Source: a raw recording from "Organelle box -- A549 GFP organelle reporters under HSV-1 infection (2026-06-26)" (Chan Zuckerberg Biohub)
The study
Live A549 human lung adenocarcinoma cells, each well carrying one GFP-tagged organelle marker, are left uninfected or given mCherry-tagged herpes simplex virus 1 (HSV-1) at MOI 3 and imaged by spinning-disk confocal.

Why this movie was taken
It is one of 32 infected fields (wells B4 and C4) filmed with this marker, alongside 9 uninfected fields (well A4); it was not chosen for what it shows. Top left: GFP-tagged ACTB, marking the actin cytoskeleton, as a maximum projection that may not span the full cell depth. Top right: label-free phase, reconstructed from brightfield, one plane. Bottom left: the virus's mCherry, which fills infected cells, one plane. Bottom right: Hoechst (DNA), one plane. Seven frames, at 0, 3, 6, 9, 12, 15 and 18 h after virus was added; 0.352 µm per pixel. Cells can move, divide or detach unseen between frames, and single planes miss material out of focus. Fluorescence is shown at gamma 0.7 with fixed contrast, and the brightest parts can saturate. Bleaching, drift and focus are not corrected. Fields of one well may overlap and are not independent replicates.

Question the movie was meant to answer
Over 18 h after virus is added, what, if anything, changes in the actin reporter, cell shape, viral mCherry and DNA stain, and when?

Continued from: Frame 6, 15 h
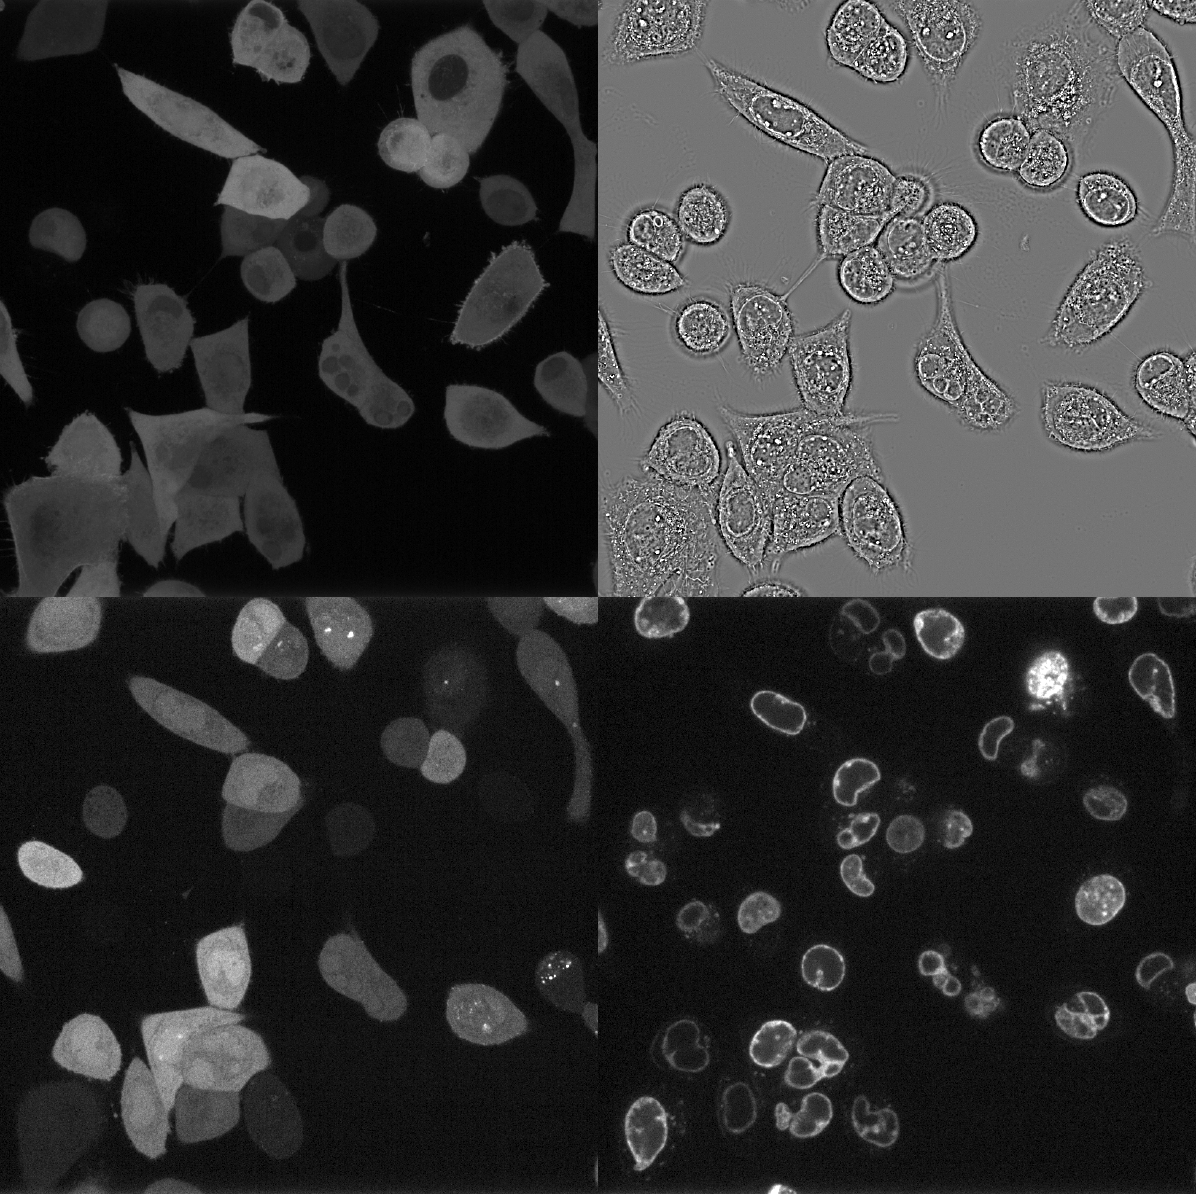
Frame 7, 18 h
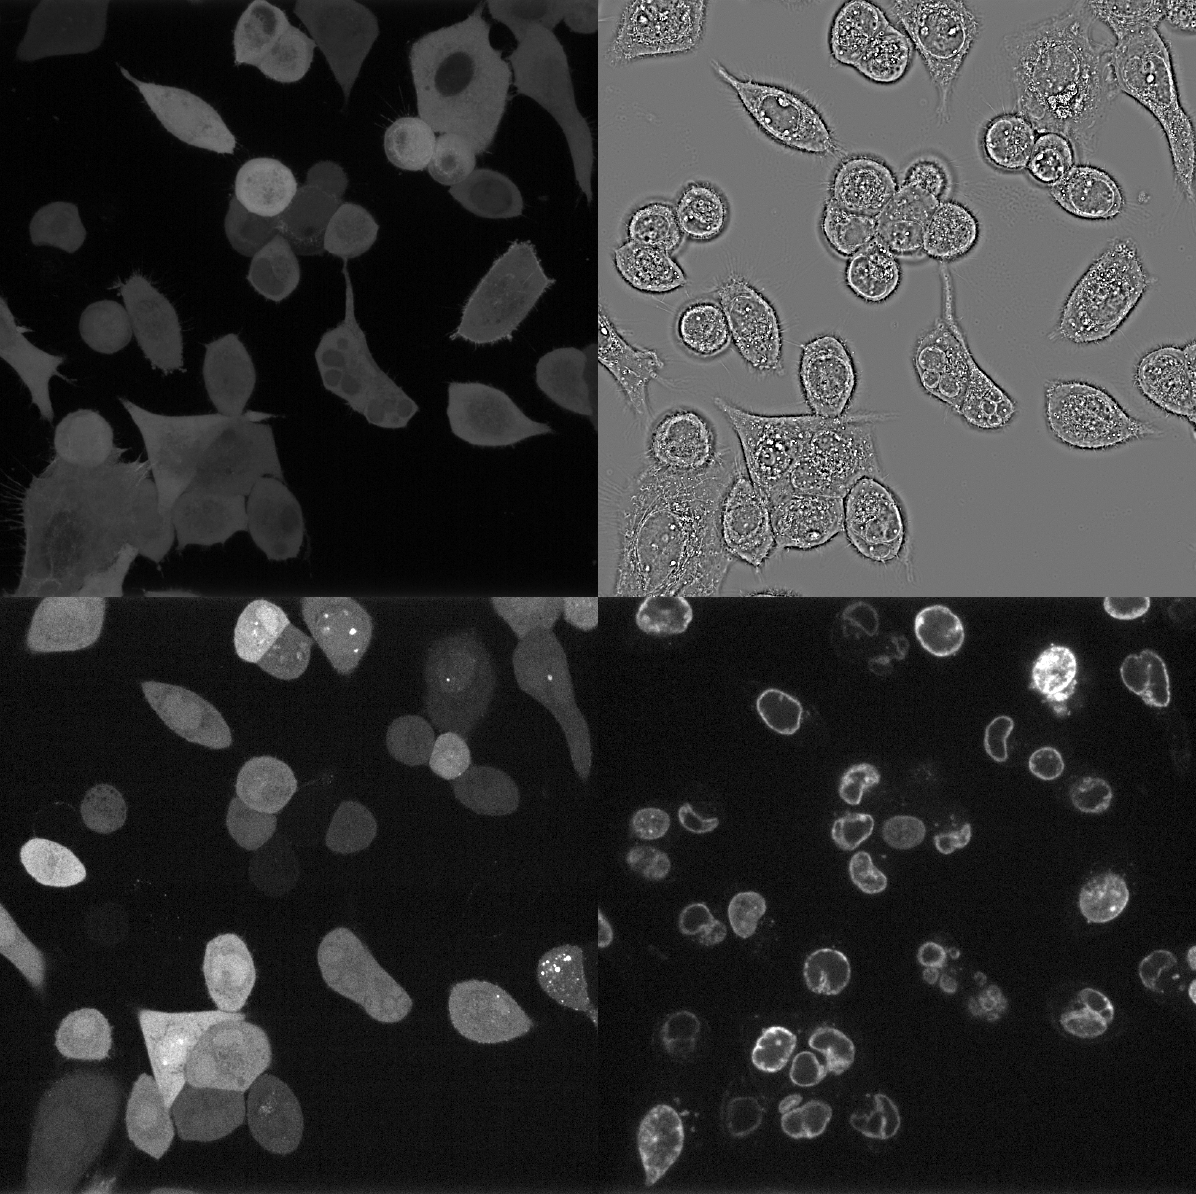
Infected cells are still building reporter and viral nuclei at 18 h, without evident lysis. The round cell of the compacted island and the lower-right and lower-left late responders have brightened. The compact right-hand cell now touching the round pair has become clearly positive, as has the bright flat ACTB-GFP cell, whose nucleus holds about 1.7 times the mCherry of its cytoplasm. In the early expressers nuclear enrichment is slight or gone, so reporter placement varies with cell or stage. The upper elongated cell's chromatin remains a rim. Sampled nuclei average about a quarter larger in area than at 6 h, fitting the enlargement seen in other HSV-1 work (PMC6832731).

Several expressers are losing adhesion. The bright polygonal cell above the island has become a sphere, as has the ragged lower-left cell, and the tall cell above the lower cluster has lost its corners. Cortical tension probably now outweighs adhesion there, yet the border cell stays spread with many fine fibres and the multinucleate pair keeps its process. The mCherry-negative beaded-border cell keeps its shape and textured nucleus.

Expression and chromatin clearing thus progress together from 6 h, whereas actin-driven contraction begins earlier and remains variable. Uninfected fields show neither chromatin clearing nor lasting retraction and are nearly covered by 18 h, so both changes accompany infection even though contraction does not track the reporter.

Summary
Actin filaments and myosin tension hold these A549 cells spread and attached, while HSV-1 uses the nucleus to express and copy its genome. At 0 h the cells formed flat islands with mostly diffuse ACTB-GFP, some bright actin puncta and no viral mCherry. By 3 h many had retracted, and by 6 h round and spindle cells were common and the puncta nearly gone. Viral mCherry appeared in about nine cells between 3 and 6 h, reached nearly twenty by 9 h, then brightened and spread to late responders through 18 h. From 6 h, and clearly by 9 h, many expressing nuclei kept Hoechst mainly at the rim, as expected if unlabelled replication compartments displace chromatin. Clearing sometimes accompanied barely detectable mCherry, so it may begin before the reporter is strong. Two cells probably fused between 6 and 9 h. Shape stayed changeable: some cells respread, others rounded by 18 h, and one late-expressing border cell spread widely. No lysis was evident.

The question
Timing is clear for viral mCherry (no diffuse signal at 3 h, faint at 6 h, widespread at 9 h, stronger at 12–18 h) and for chromatin margination: nuclei with a rim brighter than the centre rose from 6% of those measured at 0 h to 57% at 6 h and 84% at 18 h, against at most 12% in three uninfected fields. The 3 h value (38%) may partly reflect focus. Retraction starts by 3 h, mostly by 6 h: cell-covered area fell from 76% to 61%, then 57% at 18 h, while uninfected fields filled from 63–71% to 91–96%. Retraction therefore accompanies infection though it precedes detectable mCherry and does not track its level; uninfected cells were in another well, so handling is not excluded. ACTB-GFP follows cell shape, into cortex, borders and retraction fibres. Its puncta vanish only in infected fields. Its median within cells fell by 34% here and 20–26% in two other infected fields, against 2–7% in uninfected ones, so bleaching alone does not explain it. Rounding beyond the projected depth or reduced host expression could, and it is not evidence of filament loss. Three-hour gaps leave exact onsets and some cell identities uncertain.

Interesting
1. Rounding can reverse during infection. The lower trio, round at 6 h, flattened by 9 h as mCherry rose, and much of that cluster was spread at 15–18 h. Early retraction may be a transient, infection-linked adhesion response rather than terminal rounding. I am fairly confident of the respreading but not its cause. Test with mock-treated and UV-inactivated controls, faster imaging and a focal-adhesion marker.

2. Cells gained nuclei by two routes. Below the right-hand island, two single-nucleus cells at 6 h became one outline with uniform mCherry and two unlike nuclei from 9 h onward, probably by fusion. Separately, a single-nucleus spindle at 3 h gave way by 6 h to two bodies with several small nuclei each, probably by faulty division; ICP0 can cause division without chromosome segregation in other work (PMC3447814). Confidence is good for the nuclear counts, moderate for fusion and for mitotic error, low for a viral cause of the latter. Test with frequent imaging of membrane and histone markers.

3. The two brightest Hoechst nuclei at 6 h belong to the mCherry-negative beaded-border cell and the late-expressing flat cell. DNA content or dye load might delay expression, or this may be chance. Confidence is low, since ordinary nuclei also lag. Test by relating onset to integrated Hoechst across fields, and by varying dye dose.

